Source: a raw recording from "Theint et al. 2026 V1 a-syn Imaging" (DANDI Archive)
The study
Lewy body dementias involve alpha-synuclein aggregates in cortical neurons and impaired visual perception. The authors injected primary visual cortex (V1) of Thy1-jRGECO1a mice with alpha-synuclein pre-formed fibrils, which seed aggregates, or a control solution, then imaged awake mice through a cranial window over the following months.

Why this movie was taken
It is one of many recordings collected to compare spontaneous and visually evoked activity. This head-fixed mouse faced a black screen, with no visual stimulus, 1 month after injection; the file does not say which injection. The plane is in upper layers of V1. jRGECO1a brightens when neurons and their processes fire; it does not report aggregates. Left: fluorescence. Right: rise above each pixel's 30th percentile in this clip, 0% (black) to +73% (white), same field; faint flickering grain is photon noise. The clip is a 59.6 s excerpt (600 of 3000 raw frames, 10 Hz, 4 averaged per frame, 0.4 s per frame), so fast events are blurred. Pixels are 1.1 µm; each panel is about 0.4 mm wide. Frames were rigidly aligned and smoothed; depth motion and bleaching were not corrected. The clip was not chosen for its content and may be uneventful.

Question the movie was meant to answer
Which cells or processes change brightness without visual stimulation, when, where, and how strongly?

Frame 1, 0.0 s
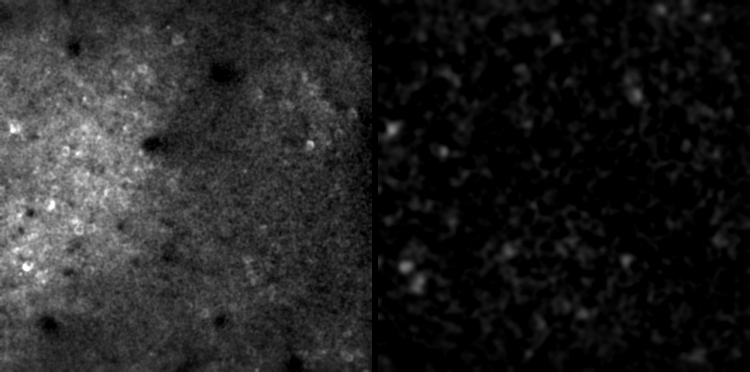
The tissue is upper-layer V1 in an awake mouse, where excitatory neurons sit in a dense felt of dendrites and axons. When a neuron spikes, voltage-gated channels admit calcium and jRGECO1a brightens, then dims as calcium is buffered and pumped out. In other Thy1-jRGECO1a mice the signal halves in about 110–180 ms (PMC6181368), so within one 0.4 s frame an isolated burst should already fade to well under half. Several cell bodies appear as small rings, because the sensor carries a nuclear export signal and fills only the cytoplasm. The haze between them is neuropil, and the larger dark gaps are probably blood vessels, which carry no sensor. The neuropil is brighter on one side of the field, which could reflect expression, depth or shading by vessels rather than activity.

With only a black screen, any firing must come from ongoing cortical, thalamic and arousal-related input. The clip probes how sparse or shared that firing is; alpha-synuclein seeding could alter it, but the injection is unknown here.

The network is mostly quiet now. A few soma-sized spots stand above baseline, the strongest by very roughly 40%, and several coincide with ring-shaped or bright cells in the brighter region. These neurons have probably just fired, while the neuropil shows no shared rise. The fainter flecks cannot be told from photon noise.

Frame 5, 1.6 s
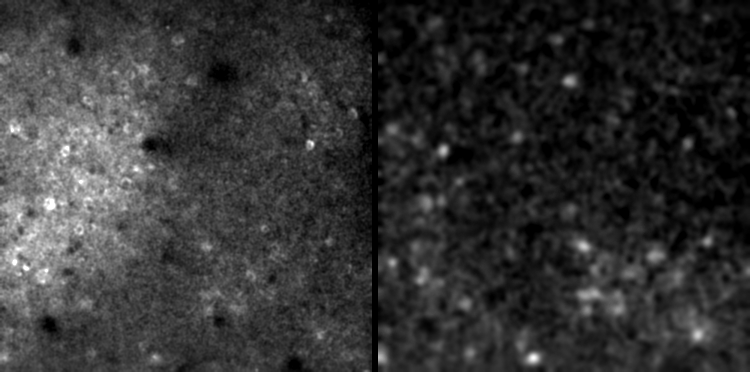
The network moves from sparse firing to a broader, shared rise. Up to 0.8 s only scattered cells stand out: a pair active at the start peaks at 0.4 s and fades as calcium is cleared, while a cell at the field's edge builds from 0.4 s to a peak at 1.2 s, probably adding spikes. At 1.2 s the neuropil lifts by about 6–8% across the whole field. By 1.6 s the rise concentrates along one side of the field, in a zone that crosses both the brighter and the dimmer half: neuropil there is about 11–12% up, against 5–6% on the opposite side. About 20 soma-sized spots stand out, several of them 45–60% above baseline and clustered in the dimmer half.

This looks like a regional group of neurons recruited together, their dendrites and incoming axons adding the haze, probably through shared recurrent or arousal-related input. The mouse's behaviour is not shown, so the trigger is unknown. The fine structure of the tissue stays as well matched as in the quiet frames, so a depth shift is unlikely to have made this rise.

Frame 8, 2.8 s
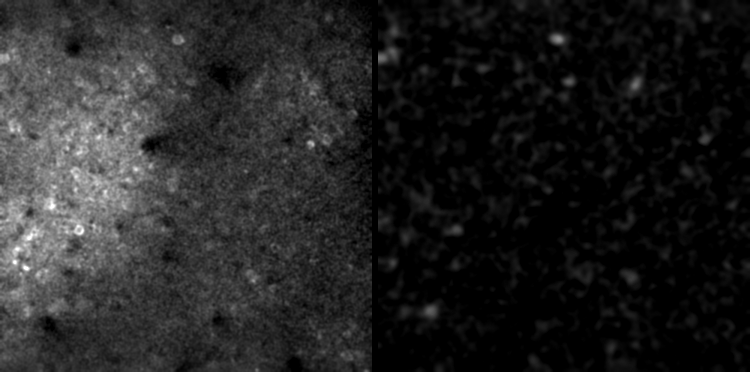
The shared burst ends and the network returns to sparse firing. Neuropil falls first outside the active zone, to about 3% at 2.0 s, while inside it stays 7–9% up and fades only by 2.8 s, so local input or firing outlasts the field-wide component. Individual neurons also persist. One group member and one cell at the field's edge are stronger at 2.0 s than at 1.6 s, and the edge cell is still about 50% up at 2.4 s; with this sensor that means continued spiking rather than a single slowly clearing burst. Another group member stands out only from 2.0 s, and a ring-shaped neuron far from the group brightens at 2.4 s and remains up at 2.8 s. These staggered times favour separate spiking within the shared episode.

By 2.8 s the neuropil rise is nearly gone field-wide, probably because recurrent and incoming activity has fallen; the fine structure of the tissue is unchanged, so movement is not needed to explain it. One conspicuous ring-shaped neuron stays bright in raw fluorescence yet barely exceeds its own baseline now, so its brightness mostly reflects resting signal rather than new firing.

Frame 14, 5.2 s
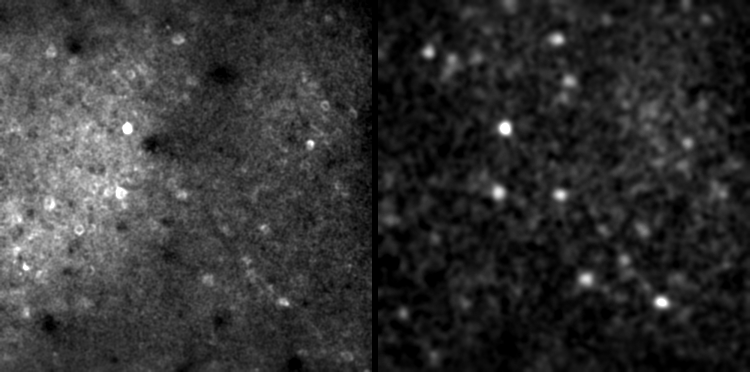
The network passes from isolated firing, through near-silence, into a second shared rise. One neuron in the brighter region flares at 3.2 s, stays strong at 3.6 s and is down to about a quarter by 4.0 s, probably a spike burst that continued into the second frame before calcium cleared. Two neighbouring spots at the field's edge brighten together at 3.6 s, a third joins at 4.0 s, and all fade by 4.4 s, consistent with shared local input or with processes of one cell.

At 4.4 s the neuropil is at its lowest so far. Scattered neurons and neuropil then rise together at 4.8 s and further at 5.2 s, when neuropil is about 5–11% up and strongest in the upper part of the dimmer half, and one neuron beside a vessel reaches at least 73% above baseline. Haze and cells rising in step across both halves suggest renewed common drive. A beaded process, probably a dendrite or axon, leads to another bright spot that also reaches the top of the scale. The tissue's fine structure does not shift, so the rise is most likely activity.

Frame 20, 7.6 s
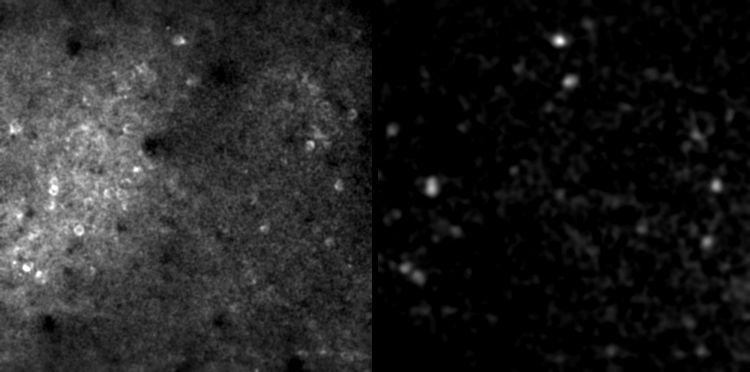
The second shared rise ebbs over about a second, and a small further rise follows before sparse, staggered firing returns. At 5.6 s neuropil is still about 7% up, although most of the neurons active at 5.2 s have dimmed, as expected for this fast sensor; it falls by 6.0 s. The bright spot at the end of the beaded process stays about 35% up until 6.0 s, so it probably kept firing. The neuron beside the vessel also remains 35–40% up through 6.0 s, then flares again to at least 73% at 6.4 s, when the neuropil lifts once more by 6–7%; its second burst therefore comes with a weak shared rise. Two neurons in the brighter half flare together at 6.8 s and are gone by 7.2 s.

At 7.6 s the neuropil is very dark, yet two neurons that were active together at 5.2 s brighten together again, alongside several new cells. The tissue's fine structure is as well matched as before, so this is more likely repeated recruitment by shared local input than a return to a particular depth, and the dark neuropil more likely reflects a true lull.

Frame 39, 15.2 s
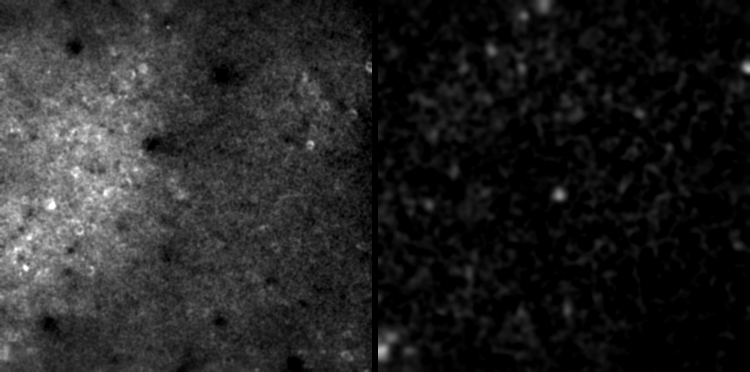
The network goes through several small shared rises, then a lull, then firing by a few separate neurons. At 8.8 s the neuropil lifts 5–7% across nearly the whole field with few strong cells, suggesting diffuse input, and a similar rise comes at 10.4 s after a quiet gap. At 11.2 s two neurons in the brighter half flare strongly over quiet neuropil; the same two fired together at 6.8 s. At 11.6 s the neuropil then rises about 10% in the brighter half but only about 4% in the dimmer one, so shared drive can be regional as well as field-wide.

After near-silence at 12.4 s, a ring-shaped neuron near the field's centre, already moderately up, exceeds the top of the scale at 13.2 s, stays high to 14.0 s, dips and rises again at 14.8 s. A corner neuron is similarly strong from 13.6 to 14.8 s. Both outlast the sensor's fade several times over, so they fired repeatedly.

One neuron lit at 7.6 s reappears briefly at 12.8 s. The fine structure changes very slightly around 12–13 s, so a small depth shift could help reveal it, but separate firing is as likely.

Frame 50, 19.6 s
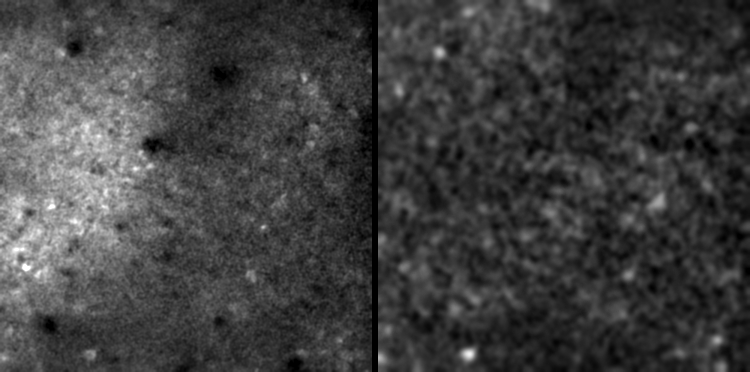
Small and changing sets of neurons fire over low neuropil, and then the neuropil of the whole field surges. The central neuron drops near baseline by 16.0 s, then rises weakly again at 17.6 s, probably with a second, smaller burst. At 16.8 s several neurons in the dimmer half brighten, one to at least 73%; it has faded by 17.2 s, when another neuron in that half peaks just as strongly. A loose group in the brighter half is up at 17.6 s, and one member becomes the strongest cell at 18.0 s while its neighbours dim, so the group overlaps in time without acting as a unit. This turnover suggests partly separate inputs or local excitability rather than one field-wide drive.

By 18.8 s only a few cells remain. From 19.2 to 19.6 s the neuropil climbs to about 13–15% above baseline in both halves, the largest rise so far, yet only about ten cell bodies stand out. Dendrites and axons carry most of the early signal, which fits widespread incoming drive, perhaps arousal-related. Some resting rings lose a little contrast, so a small depth shift is possible, but it would not easily lift both halves equally.

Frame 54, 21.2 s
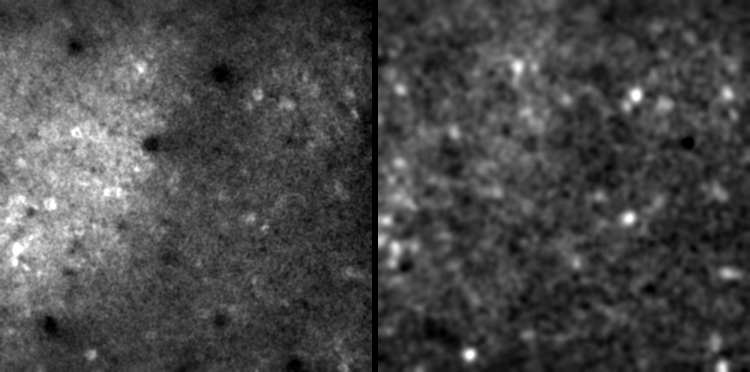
The surge recruits local neurons and grows to the largest shared rise so far. From 20.0 s five neighbouring neurons in the dimmer half, within roughly 80 µm, climb together, reaching about 55–73% at 20.4 s. They build over two frames, as expected if calcium from successive spikes adds up, and the neuropil around them is also raised by about 13%, so shared local input within a field-wide drive is the simplest reading.

By 20.8 s most of that group has dimmed by half or more and strong spots appear across both halves, including a pair beside the group that stays bright at 21.2 s. By then about 30 cells are active, and the neuropil reaches about 20% above baseline in the brighter half and 16% in the dimmer. The tissue also begins to move: from 20.8 s its fine structure departs clearly from the earlier frames, and a resting ring turns darker than its own baseline. Part of the exchange of cells may therefore be movement. A body movement with arousal could cause both the shared drive and the displacement, since running shifts the cortex in depth by several microns (PMC7318612), but the mouse's behaviour is not shown.

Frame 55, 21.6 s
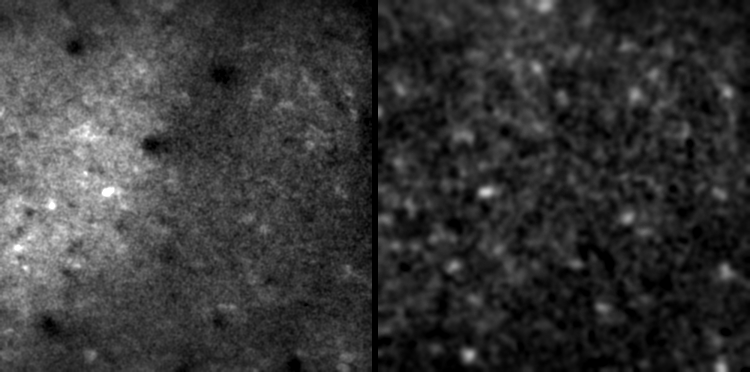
Shared activity falls back from its peak without ending, and one neuron stands out. By 21.6 s the neuropil has dropped from about 16–20% to about 10% above baseline, still as high as most earlier rises, and most strong cells have dimmed. Several neurons in the dimmer half and one near the field's edge keep a weaker rise, probably with some continued spiking.

In the brighter half, one of two adjacent ring-shaped cells becomes the strongest, very roughly 55–60% above baseline. It had climbed from about 14% at 20.8 s to 35% at 21.2 s, so it was already building, which favours added spikes. Its neighbour does not follow, so a separate burst is likely. However, the cell also changes from a ring to a filled spot, and the tissue's fine structure remains displaced and slightly smeared in this frame, which suggests that the plane has moved from nuclear level into the cytoplasm above or below. Movement may therefore exaggerate the flare.

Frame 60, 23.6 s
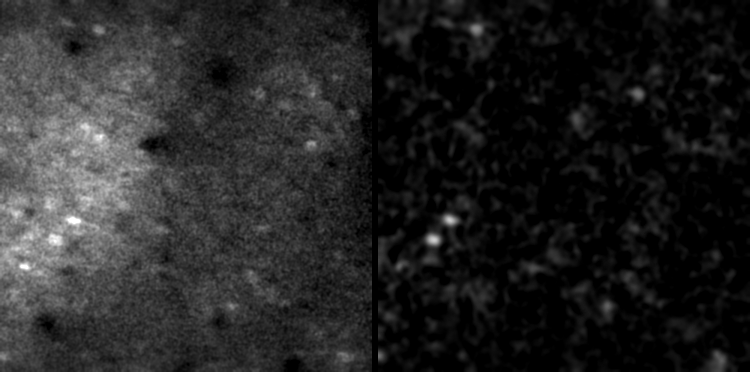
One neuron in the brighter half dominates this interval, firing strongly while the shared drive rises once more and then dies away. It jumps to at least 73% above baseline at 22.0 s, stays there at 22.4 s and is still above 50% at 23.6 s. Staying high for about 1.6 s, many times the sensor's half-decay, means sustained spiking if the cell stayed in view. The neuropil around it is not steady: it rises again to about 8–10% at 22.4 s and is about 5–8% at 23.2 s.

A neighbour about 30 µm away flares at 22.8 s, falls by half at 23.2 s and partly recovers at 23.6 s, and a ring-shaped neuron in the dimmer half weakens from 22.0 to 22.4 s before a slight recovery. The plane is displaced throughout, so repeated shifts could mimic renewed firing in both. The cell that flared at 21.6 s loses most of its rise within one frame, which is what this fast sensor would do after a burst and does not by itself imply movement.

By 23.6 s the neuropil is nearly dark, suggesting little shared drive, but horizontally smeared cells show that the tissue is moving fast, which may exaggerate the drop.

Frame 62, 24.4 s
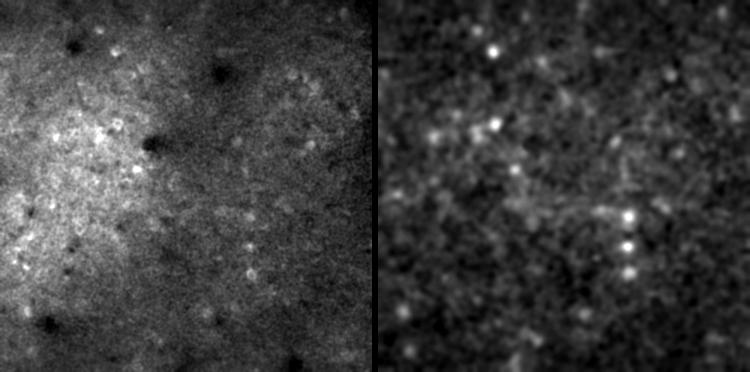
The network goes from a few isolated active neurons to a field-wide rise, as the tissue swings through its largest displacement and back. At 24.0 s the neuropil is still dark and the image is blurred by motion; two widely separated neurons in the brighter half stand out. The one near the field's edge had already been strong at 23.2 s and is now rising a second time, so it probably fired repeatedly. By 24.4 s both have weakened, different neurons nearby are strong, and the neuropil lifts by about 13% in both halves, another of the largest rises in the clip.

The clearest new set is three neurons in the dimmer half, roughly 30 µm apart in a row, which brighten together. They may share local input, and a faint band beside the uppermost could be an active process. Sharp rings return across the raw fluorescence in the same frame because the plane comes most of the way back to its earlier position. Some newly visible cells may owe their appearance to that, but the equal neuropil rise in both halves is better explained by shared drive.

The previously dominant neuron and its neighbour both vanish at 24.0 s, when displacement is greatest, so movement and calcium clearance cannot be separated there.

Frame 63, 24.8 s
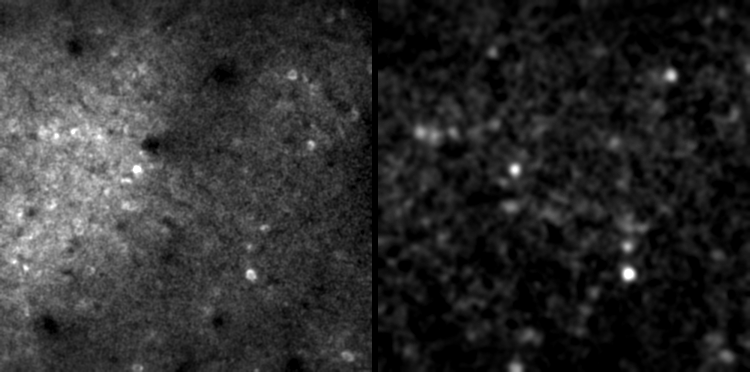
The field-wide rise falls by more than half within one frame, leaving a few strongly active neurons. The neuropil drops from about 13% to 5–6%. The row of three neurons splits up: the lowest strengthens to at least 73% above baseline and its ring brightens in raw fluorescence, the middle one weakens to about 50%, and the uppermost falls from above 70% to about 25% along with the faint band beside it. The lowest probably kept firing, while the falls of the others match the sensor's decay after a single burst; so a common input could have started all three without holding them together. The band and the uppermost cell fading together fits a process of that cell.

In the brighter half, the neuron near the central vessel also strengthens as two others lit at 24.4 s fade, suggesting its own spiking, and a ring-shaped neuron in the dimmer half rises too. The plane is close to its earlier position in both this frame and the last, so this turnover is more likely firing than movement, though a small residual shift remains possible.

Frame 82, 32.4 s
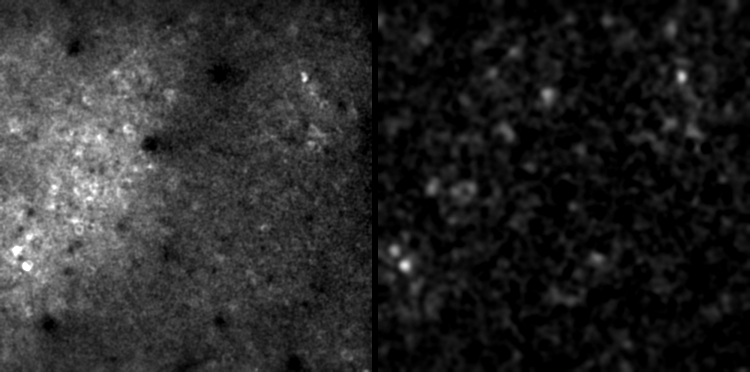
The network returns to sparse firing, with small sets of neurons taking turns around one more shared rise. The neuron that strengthened at 24.8 s stays high until 25.6 s, about 1.2 s in all, and is down to about 20% by 26.0 s, so it fired repeatedly and then stopped. A ring-shaped neuron in the dimmer half is bright at 26.0 s, and by 27.2 s only two clear spots remain, both in the brighter half.

From 28.0 to 29.2 s the neuropil lifts across the field, peaking at about 9% in both halves at 28.4 s, then falls by 30.0 s. The tissue's fine structure is steady, so diffuse input is the likelier cause. A neuron in the brighter half climbs during this rise to at least 73% at 29.6 s, nearly recovers, and fires again at 31.2 s; on both occasions a neighbour about 33 µm away rises with it, and at 31.2 s another about 80 µm away. Shared local input or direct connections could link them.

At 31.6–32.0 s one neuron in the dimmer half rises to about 60% within a small patch of haze. By 32.4 s one of the 27.2 s neurons brightens again beside an active neighbour.

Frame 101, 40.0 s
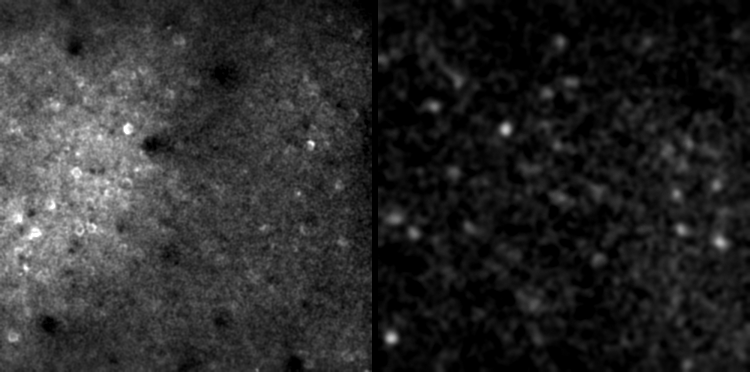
The network falls nearly silent, then undergoes a broad shared rise that breaks up into separate firing. The 32.4 s neurons have mostly faded by 33.6 s. One neuron in the brighter half is faintly up at 34.8 s, exceeds 70% at 36.0 s and is gone by 37.2 s; this fits a short burst and calcium clearance. A few cells rise together at 36.8 s with little neuropil change, and at 37.6–38.0 s the neuropil is nearly dark.

At 38.8 s about eighteen neurons rise across both halves, strongest in the brighter one, as the neuropil lifts 7–8% field-wide. A pair of ring-shaped cells stays recognisable from 36.0 to 40.0 s and the tissue's fine structure does not change, so common recurrent or arousal-related drive is the best explanation. Two neurons in the brighter half that fired together earlier, at 6.8 and 11.2 s, are again active together here.

By 40.0 s the strongest of those cells have dimmed and the haze is lower. A neuron beside the central vessel, faintly visible at 32.4 s, flared at 39.6 s and is now fading, probably after its own spikes, while several others rise in the dimmer half.

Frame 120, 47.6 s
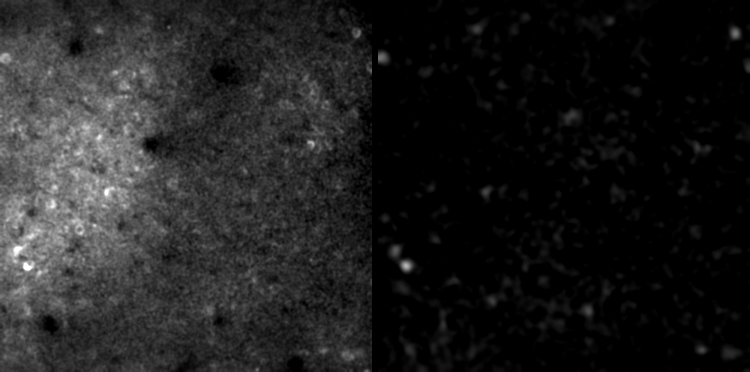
The network alternates between near-silence and small shared rises, with a few neurons firing repeatedly. By 41.2 s most active cells have dimmed, but at 41.6 s the neuropil lifts by about 7% in both halves and the ring-shaped neuron near the field's centre rises to about 70%, staying high at 42.0 s. From 42.4 to 43.2 s the neuropil is nearly dark, and again at 44.4 and 46.0 s.

A neuron in the brighter half that was still up at 40.8 s fires again at 44.8 s, before the neuropil rises by 5–6% at 45.2 s, so it leads rather than follows that weak shared rise. It dims by 46.0 s and partly recovers at 46.8 s. Another cell there is moderately raised at 44.0 s and flares strongly at 46.0 s over dark neuropil; two neighbours within about 20–30 µm join it at 46.4 s, perhaps through shared local input, and it rises again at 47.2–47.6 s when they have faded.

A corner neuron is up at 42.4–42.8 s and weakly at 47.6 s. It is silent at the equally dark 44.4 and 46.0 s and the fine structure is steady, so its own firing explains it better than a change of depth.

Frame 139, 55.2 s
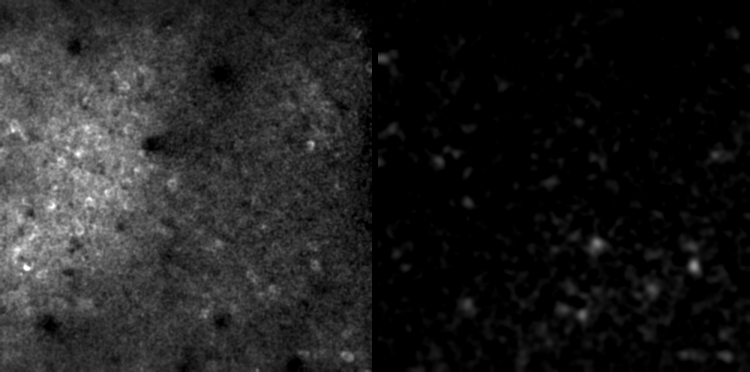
The network produces a string of weak shared rises, each with different leading neurons, and then quiets. At 48.4 s the neuropil lifts by about 5% in both halves and one of two adjacent ring-shaped neurons in the brighter half exceeds 70%; its neighbour follows at 49.6–50.0 s at about 47%, after the first has fallen to about 30%. Both rings stay visible, which favours real firing in turn, perhaps within a shared local circuit. At 50.0 s a neuron near the field's edge in the dimmer half nears the top of the scale, with neuropil only about 4% up.

At 50.8–51.2 s the rise favours the brighter half and a new set dominates, led by two neurons there that stay at about 60–70% for both frames. Common drive could reach different neurons in turn. One dimmer-half neuron is raised at 48.4–50.0 s, silent at 50.8–52.4 s and up again at 52.8 s; with the fine structure unchanged, this is probably intermittent spiking.

Neuropil falls at 51.6–52.4 s and recovers only weakly at 53.6 s. By 55.2 s moderate activity is mainly in the dimmer half, where one neuron from 48.8 s reappears.

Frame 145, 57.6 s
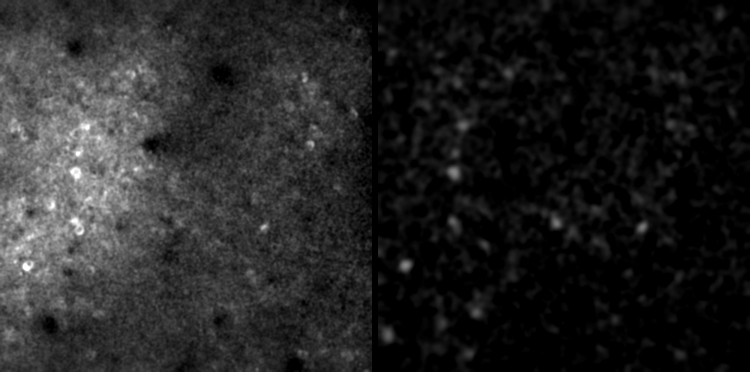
The network quiets, then produces one abrupt but modest shared burst. The moderately active dimmer-half neurons mostly fade by 55.6 s. By 56.4–56.8 s the neuropil is nearly dark and almost no cell stands out, so there is little common drive.

At 57.2 s the neuropil lifts within one frame, by about 5–7% on the side of the field that includes the centre and about 3% elsewhere. About seventeen neurons in both halves fire together, led by one in the brighter half and one in the dimmer half, each more than 60% above baseline. Several, including the dimmer-half cell, were already faintly visible in raw fluorescence, and a nearby ring stays recognisable throughout. The tissue's fine structure is close to normal, so this is probably real recruitment by recurrent or arousal-related input.

By 57.6 s most haze has gone. The two leading neurons have fallen to about half or less of their peak but remain raised, consistent with calcium clearance plus some continued spiking, and another ring-shaped neuron near the field's edge rises moderately, by about 35%, only now, suggesting slightly later spiking.

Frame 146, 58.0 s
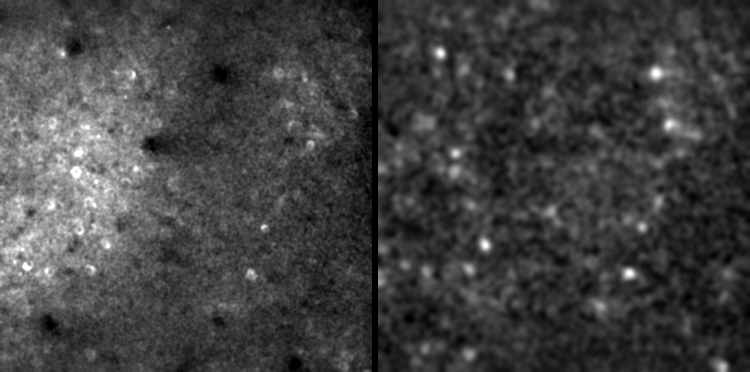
A far larger field-wide rise follows the 57.2 s burst within a second. The neuropil jumps to about 15% above baseline in both halves, roughly three times the earlier burst, and more than twenty cell bodies stand out. The strongest include two in the upper part of the dimmer half, one lower there, and several in the brighter half. The second upper cell has a short band running from it, perhaps an active dendrite or a neighbouring process.

The cells are not a fresh set. Seven of the seventeen active at 57.2 s are active again, and about half of the present ones also fired in the surge at 19.6–20.4 s, where chance would give about a fifth. The same drive, probably arousal-related and amplified by recurrent connections, may therefore favour a particular set of neurons.

A small depth shift accompanies the rise: resting rings lose a little contrast and the fine structure resembles that at 19.6–20.4 s, which could help reveal the same cells. It is much weaker than the displacement around 24 s and would not lift neuropil equally everywhere. The edge neuron from 57.6 s stays about 35% up, and the leading cell of the burst rises again, so both probably kept firing.

